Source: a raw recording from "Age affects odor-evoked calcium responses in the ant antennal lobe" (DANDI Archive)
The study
The authors image calcium in the antennal lobe of living clonal raider ants (Ooceraea biroi) given five general odorants, two alarm pheromones or paraffin oil solvent, and ask whether odour coding differs between young, nurse-like ants (about two weeks old) and older, forager-like ants (about two months).

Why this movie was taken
It is one trial of that collection, not chosen for what it shows. A 60-day-old worker gets 48% 4-methyl-3-heptanone (alarm pheromone), triggered from 2.4 to 7.4 s. GCaMP6s reports calcium in Orco-positive olfactory sensory axons in the glomeruli. Right lobe; up lateral, right anterior (picture may be rotated or mirrored). Two-photon; top row, mean of 4 planes 25-70 µm deep; bottom, mean of 4 planes 85-130 µm deep; other glomeruli are missed. Left, fluorescence; right, dF/F against the first 3 volumes (dark grey none, brighter a rise, black a fall). 40 volumes, 1.21 s apart, 0-47.18 s; 0.385 µm per pixel. Planes were aligned in x and y only: depth shifts can give flicker or bright and dark mottling, and bleaching slow dimming.

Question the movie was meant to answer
Does calcium in the antennal lobe change around the pheromone stimulus in this older ant and, if so, where, when and for how long?

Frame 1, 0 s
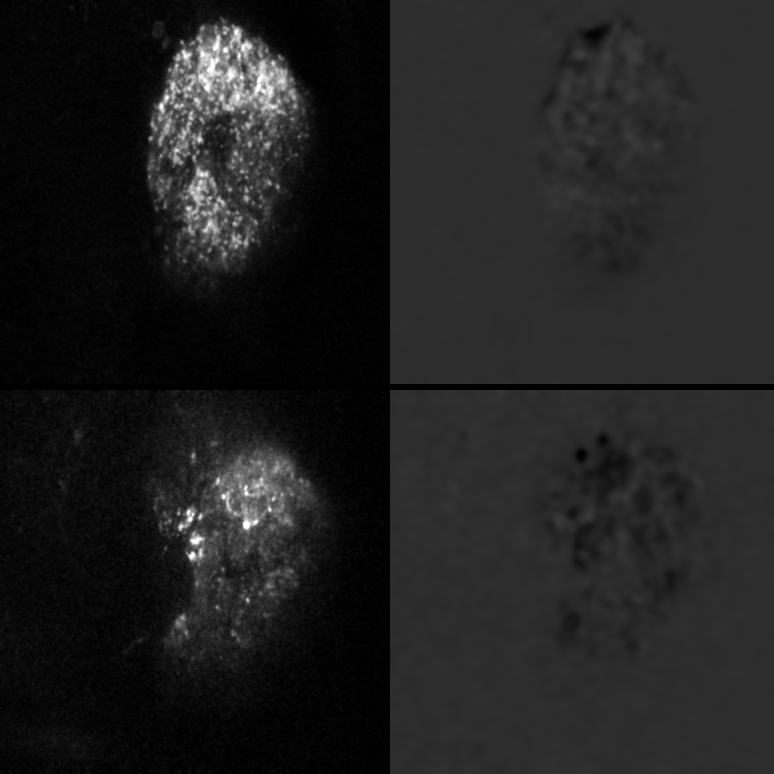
The antennal lobe is the ant's first olfactory relay, seen here through the sensory axons that feed it. In insects generally, olfactory neurons expressing the same receptor send their axons from the antenna to a shared glomerulus, where they synapse onto projection neurons and local interneurons. Odour-driven spikes open calcium channels in the axon terminals, triggering transmitter release, so GCaMP6s here reports sensory input rather than the lobe's output. Clonal raider ants have about 500 glomeruli, and earlier work found that alarm pheromones activate only a few of them. This trial asks which terminals respond in an older worker, and for how long.

At 0 s the pheromone has not been triggered and the axons are at rest. Punctate terminals and axon branches densely fill the shallower lobe around a dim core; the deeper planes have sparser signal, with bright clusters along one edge and a rounded, glomerulus-like patch laterally. This resting brightness reflects axon density and GCaMP6s level as well as calcium. No glomerulus stands out in dF/F, as expected for a volume that belongs to its own baseline. Two small lateral spots in the deeper planes lie below baseline, either from a depth shift or because those terminals brighten in the next two volumes.

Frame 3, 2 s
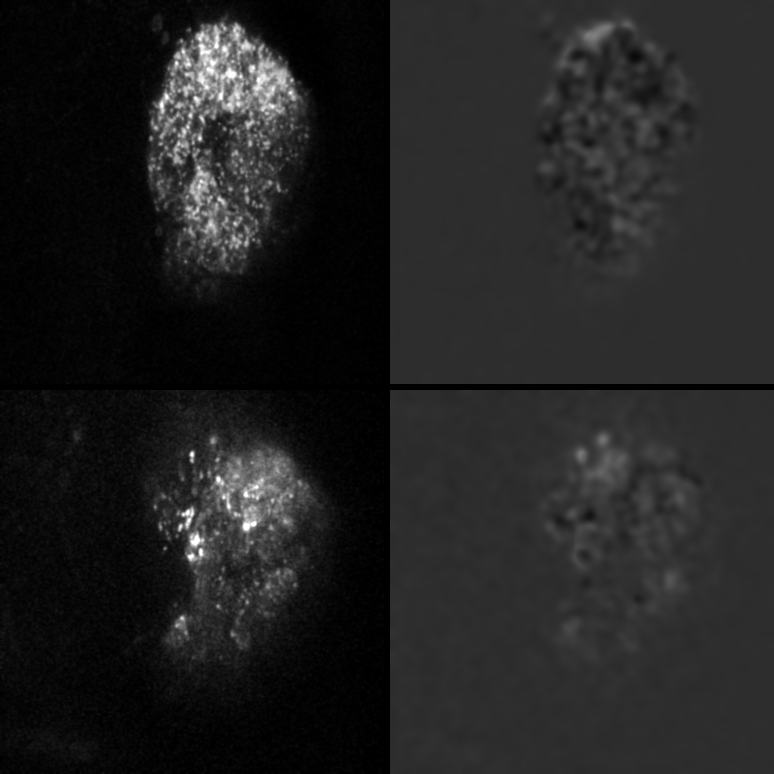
The receptor axons show no clear odour response yet; this volume falls right at the trigger, and the pheromone still has to travel to the antenna, reach the receptors and raise terminal calcium enough for GCaMP6s to report it. Instead, the tissue has probably shifted slightly in depth. In the deeper planes, new bright puncta appear beside the cluster along the lobe's edge, and the two lateral spots that were below baseline now lie above it, along with a diffuse patch beside them. Nearby terminals darken, one inside a brighter ring, while the shallower lobe becomes mottled and its lateral rim flips from dark to bright.

Such paired gains and losses at both depths fit axons moving through the imaging planes, perhaps from haemolymph pumping or muscle activity, better than firing confined to one glomerulus. This favours the depth-shift explanation for the lateral spots, although spontaneous activity remains possible. This volume also belongs to the baseline, so a very early response would be understated.

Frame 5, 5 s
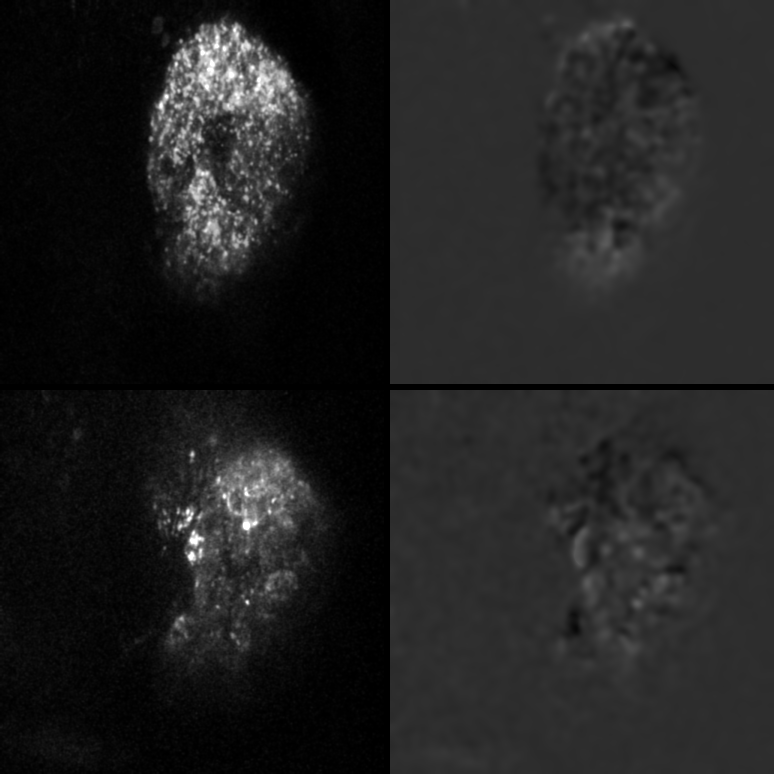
The receptor axons still show no convincing pheromone response, although the odour valve has been open for about 2.4 s; the lobe has mainly moved again. In the deeper planes, the lateral spots and neighbouring patch rose further just after the trigger, then fell below baseline within one volume as their bright puncta faded from the fluorescence. They had also been below baseline at 0 s, so axons slipping into and back out of the planes explain this better than calcium, which should not drop so abruptly in GCaMP6s terminals. A rounded glomerulus on the anterior side did the same more gently: its middle brightened at 4 s, by roughly a third, and lost most of that by 5 s. The crescent of gain beside dark streaks at the posterior cluster likewise looks like displaced bright axons.

One change deserves watching: the medial end of the shallower lobe now carries a weak, diffuse rise. Its timing would fit early odour-driven calcium entry, but its blurred border and the simultaneous losses elsewhere suggest deeper or neighbouring tissue moving into view. Sustained growth in a fixed, glomerulus-shaped area would favour sensory input.

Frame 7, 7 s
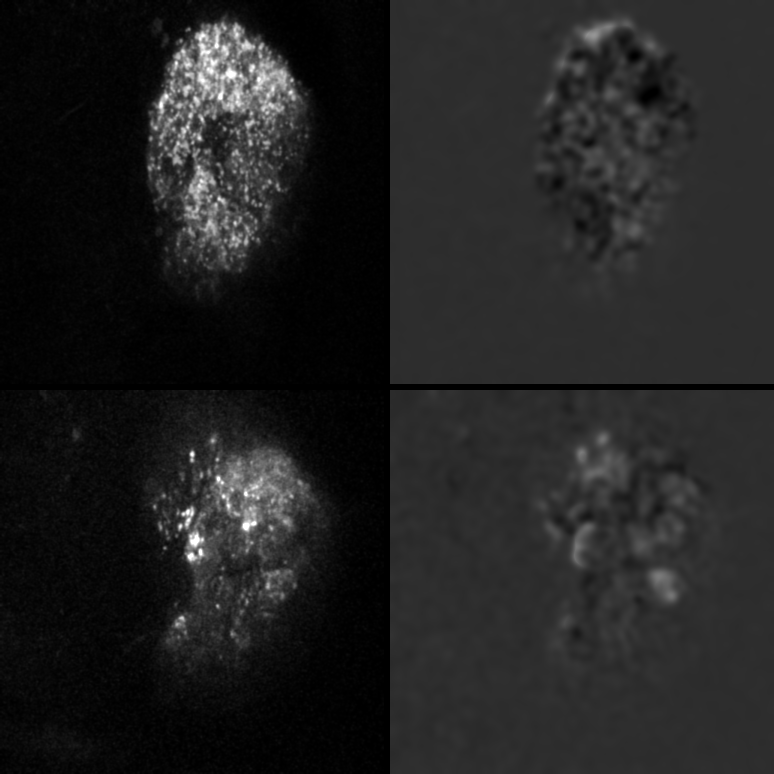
One small group of receptor axons, at the anterior side of the deeper lobe, now gives the best candidate for a pheromone response. Its compact patch was only weakly above baseline at 5 s, clearer at 6 s and brightest now, still within the odour pulse. It overlies a rounded, glomerulus-like structure about 13 µm across, already visible at rest. Tissue position contributes, because this glomerulus also brightened briefly at 4 s, when the lateral spots were raised. Yet those spots are less bright now than at 4 s, while the glomerulus as a whole is about a tenth brighter. Such an excess fits terminals firing repeatedly, with calcium entering faster than it is cleared; input confined to one glomerulus would suit the sparse alarm-pheromone coding known in this ant.

The lobe is still moving, so this remains provisional. The posterior crescent still hugs bright axons, and weaker anterolateral patches in the deeper planes could be either input or motion. The shallow medial rise has faded while the odour is still on, which argues against sustained input there. In the shallower lobe, a compact anterolateral area has begun to fall below baseline since 6 s; whether axons there are losing activity or leaving the planes is not yet clear.

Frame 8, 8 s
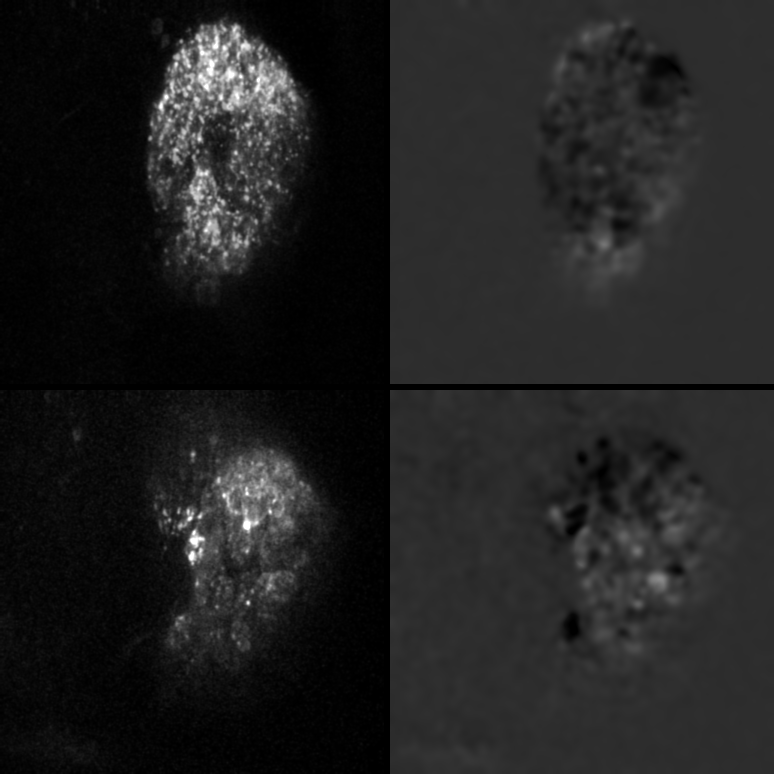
The candidate glomerulus on the anterior side still carries a rise just after the odour valve closed at 7.4 s, although the lobe has shifted abruptly again. Its patch is smaller and slightly more posterior, and the dark spot at its anterolateral edge, present at 5 s, is back, so movement is distorting its shape and size. Yet the lateral spots have gone dark, as they also did at 5 s, when this patch was only weakly above baseline. If the axons are back at a similar depth, the brighter patch favours real calcium entry over displacement alone. Persistence past valve closure would fit lingering odour and the slow decay of GCaMP6s, but one volume cannot separate these.

The compact anterolateral fall in the shallower lobe is now plain, and it has kept deepening since 6 s through this swing. It could be axons losing resting activity or tissue slowly leaving the planes. Elsewhere, losses across the lateral and posterior deeper lobe, beside scattered medial gains, look like motion. The shallow medial rise has returned along with the dark lateral spots, tying it to tissue position rather than to pheromone input.

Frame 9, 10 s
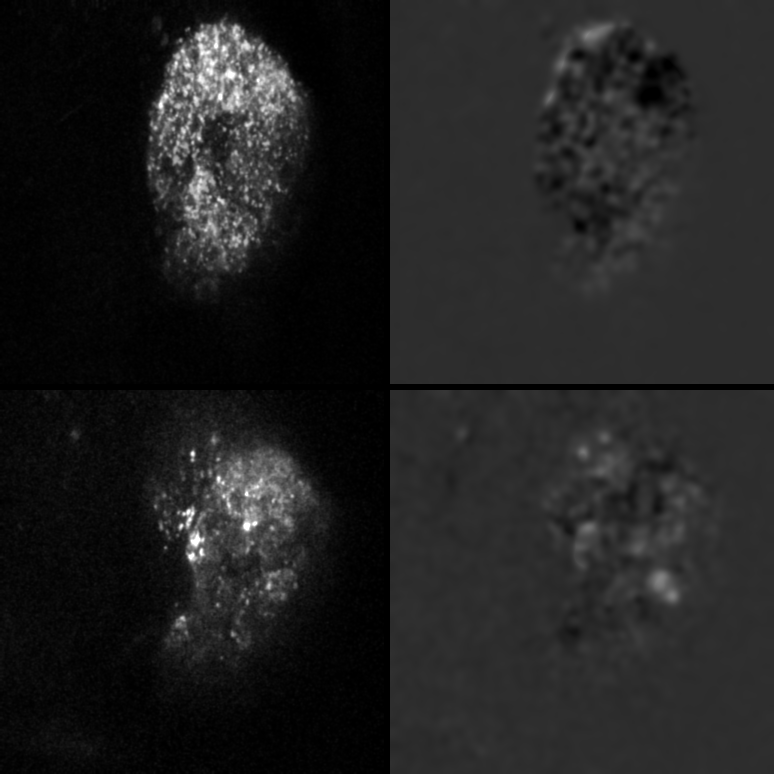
The receptor axons of the candidate anterior glomerulus still hold raised calcium about 2 s after valve closure, and this volume strengthens the case for real pheromone input. The lobe has swung back again: the lateral spots and their diffuse neighbour have returned above baseline with their puncta, the posteromedial dark patch has largely faded, and the shallow medial rise has weakened. The anterior patch nevertheless stays bright, so it has now survived both tissue positions, whereas most other changes keep following the movement.

The patch also regains its anterior part. The dark spot beside it is gone, and a second, smaller bright spot adjoins it anteromedially, over the same cluster of terminals. This could be more of the same glomerulus coming back into the planes or a neighbouring glomerulus; averaging over depth prevents a choice. Residual odour, continued receptor firing or slow GCaMP6s decay could each sustain the signal.

The shallower lobe shows no comparable focal rise, only mottling and a bright lateral rim. Its one focal change is the anterolateral fall, which deepens again although the lobe has swung back, so the fast swings alone do not make it.

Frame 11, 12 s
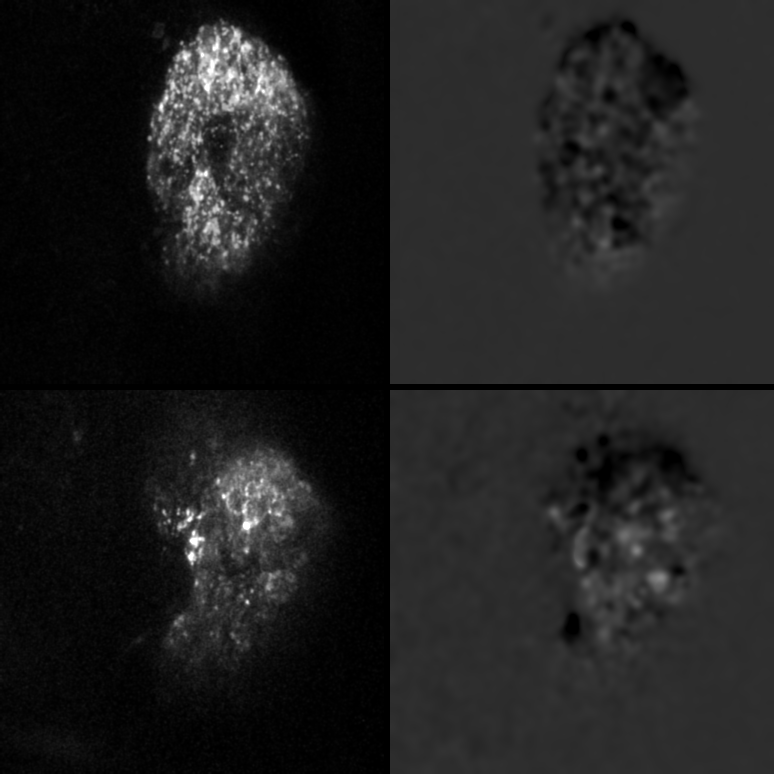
The candidate anterior glomerulus still holds raised calcium nearly 5 s after valve closure, now through a second abrupt swing of the lobe. Its patch was still strong at 11 s. It then shrank and moved slightly posteriorly as a dark spot reappeared on its anterolateral side, the same distortion seen at 8 s. The lateral spots have again fallen below baseline with their puncta, and the shallow lateral rim has darkened, so the axons are probably back near their 8 s depth. The smaller anteromedial spot faded sharply with this shift, so its loss cannot be read as calcium clearance.

Persistence this long makes slow GCaMP6s decay alone less likely; lingering pheromone or continued receptor firing probably contributes, though motion hides whether the signal is falling. The anterolateral fall now reaches the deeper planes as well and covers a larger area in the shallower lobe. Part of its spread comes with this swing, but the shallow part has been growing since the odour pulse. A small central spot has been weakly raised since about 6 s and has hardly changed. It could be weak input, but it lies among bright puncta with losses close by, so displacement remains as likely.

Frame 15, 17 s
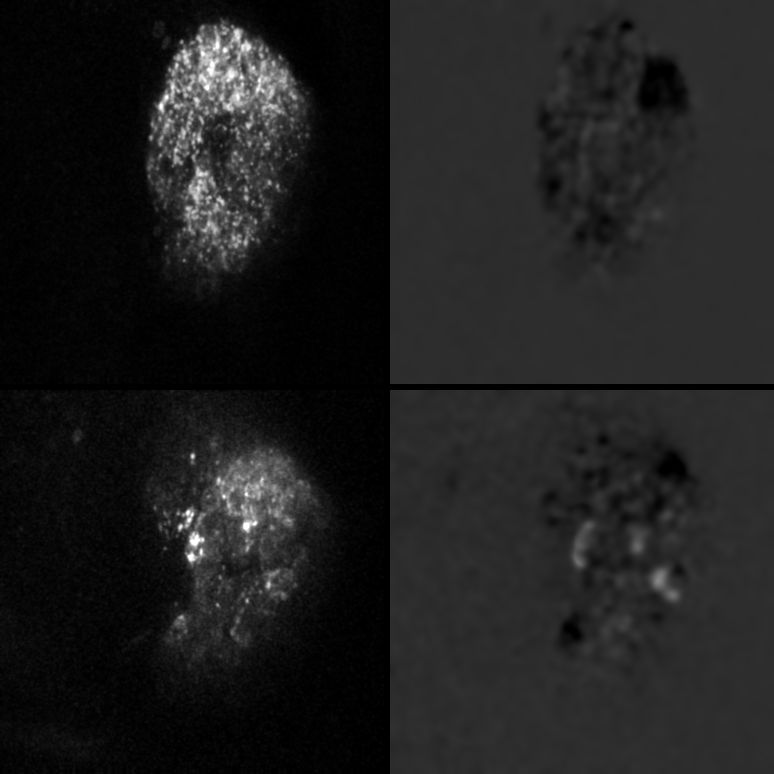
The candidate anterior glomerulus still holds raised calcium almost 10 s after valve closure, with no clear decline since 13 s. The smaller anteromedial spot returned at 13 s and has stayed, so its loss at 12 s was displacement rather than calcium clearance. GCaMP6s halves in roughly 0.4-1.8 s in mouse cortical neurons (PMC4177405), so decay alone should have faded by now; lingering pheromone or continued receptor firing probably sustains the signal. However, the lobe has settled into a steadier position, and the patch's dark neighbour and the posterior crescent persist too, so a lasting offset from baseline could contribute.

As the broad mottling and lateral losses fade, the anterolateral fall stands out at both depths. In the shallower lobe it began during the odour pulse and has deepened almost steadily since, to about a fifth below its starting fluorescence. These axons may be less active than during baseline, through odour-driven suppression or a decline in spontaneous firing. Tissue slowly leaving the planes could look the same, and in this ant's propionic acid trial the same area also dimmed over the first 15 s, by about half as much relative to its neighbours. The central spot persists too, leaving weak input possible, but it overlies bright puncta and may be displacement.

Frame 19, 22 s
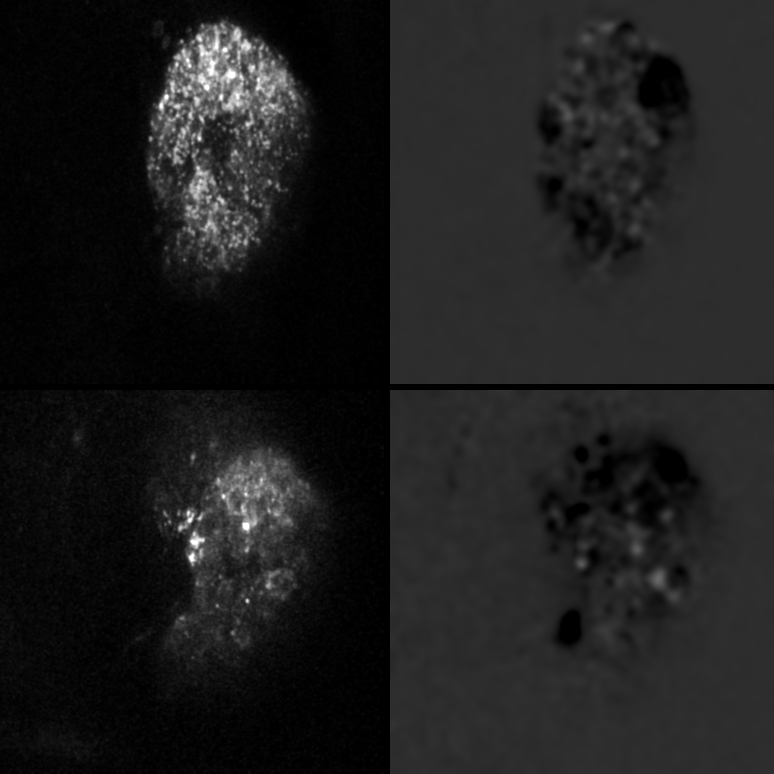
The candidate anterior glomerulus still holds raised calcium about 15 s after valve closure, but its signal may be starting to wane. The main patch and its anteromedial neighbour stay strong at 18 s and are somewhat weaker by 21 s. They dim further at 22 s, but the lateral spots swing from above to well below baseline in that same volume, so the last step is partly displacement. Falling receptor firing as pheromone clears would fit the slower dimming.

Two compact losses deepen instead. The anterolateral fall widens at both depths, and the posteromedial patch grows darker as the terminals there fade in the fluorescence. Both stay dark at 21 s, when the lateral spots brighten, so the rapid swings alone do not explain them. These axons may have lost resting activity, through odour suppression of their receptors or presynaptic inhibition by GABA-releasing local interneurons, as known in flies (PMC4994068). The posteromedial loss is not specific to the pheromone, however: in this ant's propionic acid trial the same terminals darken even more. Slow depth drift is therefore the simpler reading there, especially as the posterior crescent is also breaking up.

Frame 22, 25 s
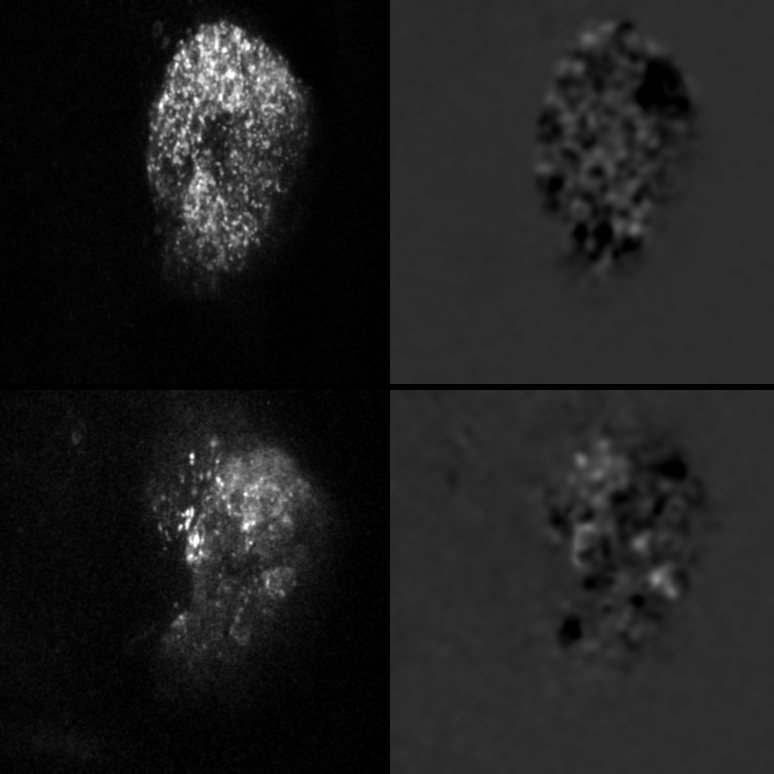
The receptor axons of the candidate anterior glomerulus still hold raised calcium nearly 18 s after valve closure, although less than soon after the odour. Between 23 and 25 s the lobe swings back: the lateral spots go from below to above baseline with their diffuse neighbour, bright puncta return near the posterior cluster, and its crescent re-forms. The candidate patch is again clear, joined to its anteromedial neighbour, so part of the dimming at 22 s was displacement. Yet the lateral spots are now almost as bright as at 10 s, while the main patch is weaker than it was then and the anteromedial spot has lost about half of its rise. Some real waning is therefore likely, as expected if pheromone is clearing slowly from the receptors.

The same swing weakens the case for suppression. The posteromedial fall shrinks, as does the anterolateral fall in the deeper planes, so both depend at least partly on tissue position. The anterolateral loss stays dark in the shallower lobe, where reduced resting activity remains possible. New dark spots at the shallow medial end, beside small gains, are probably motion.

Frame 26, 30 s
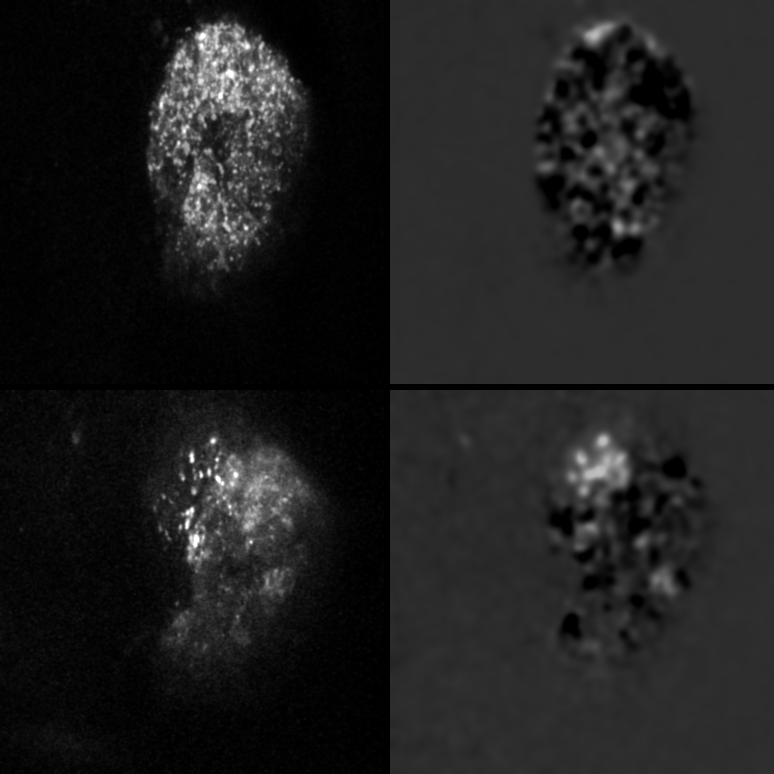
The antennal lobe is probably drifting to a new depth, bringing bright lateral axons into the deeper planes. Their rise keeps building through 27-29 s and by 30 s is the strongest change in the lobe, over 20 s after valve closure. It joins the familiar lateral spots to their diffuse neighbour, and more bright puncta appear there in the fluorescence. Meanwhile new losses open around the posterior crescent, the shallow lateral rim brightens and mottling deepens. A late burst of receptor firing remains possible, but these structures have followed tissue movement throughout, so a delayed pheromone response is unlikely.

The candidate anterior glomerulus has probably lost most of its odour-driven calcium. Its patch is only slightly dimmer than at 25 s, but the lobe's new position should have made it brighter. The lateral spots now look much as they did at 4 s, before the response was clear, and the glomerulus as a whole is no brighter than it was then. What remains is a redistribution, with its posterior edge brighter and its anterolateral side darker, as if the planes cut it at a different level. Slow dimming of the lobe could hide a small remaining rise.

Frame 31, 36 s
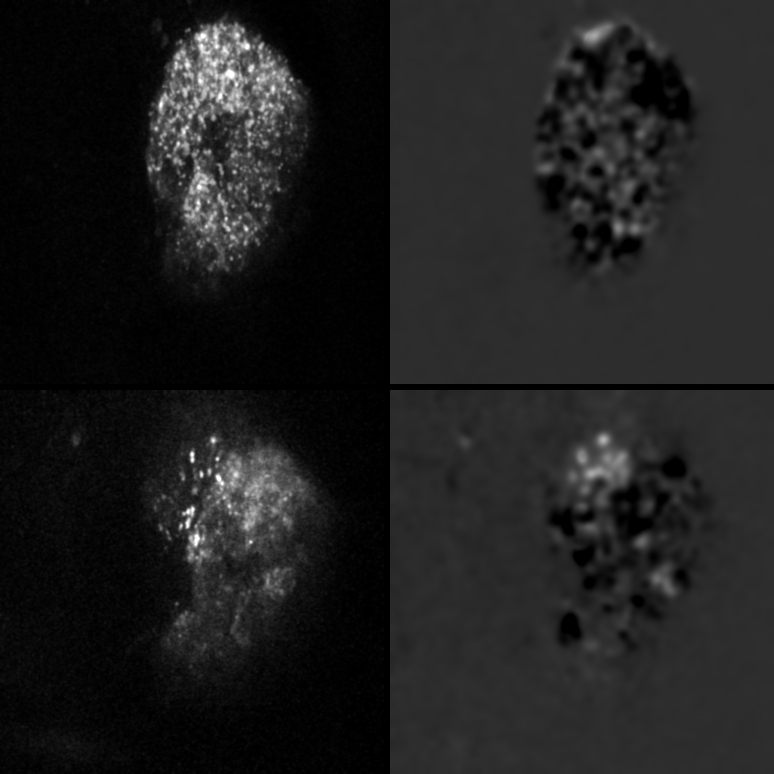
The antennal lobe has settled near its new depth, and the receptor axons show no new odour-like response. The lateral rise jumps down at 31 s, recovers most of the way by 34 s and eases slightly by 36 s, while its puncta keep the same arrangement. That fits axons bobbing slightly in and out of the planes better than a late burst of firing, which should rise and then decay.

Parts of the candidate anterior glomerulus stay modestly above baseline almost 29 s after valve closure, with little change since 31 s and the dark neighbour still alongside. The glomerulus as a whole, however, remains no brighter than at 4 s, when the lateral spots were similarly raised and the response was not yet clear. Lingering pheromone could still drive these terminals weakly, but a lasting change in the level at which the planes cut the glomerulus explains the bright and dark halves together.

The posterior crescent turns from a gain to a loss at 31 s and stays dark, and central losses in the deeper lobe broaden and merge, whereas the anterolateral and posteromedial falls barely change. Tissue displacement, with some bleaching, explains this more simply than newly started inhibition so long after the odour.

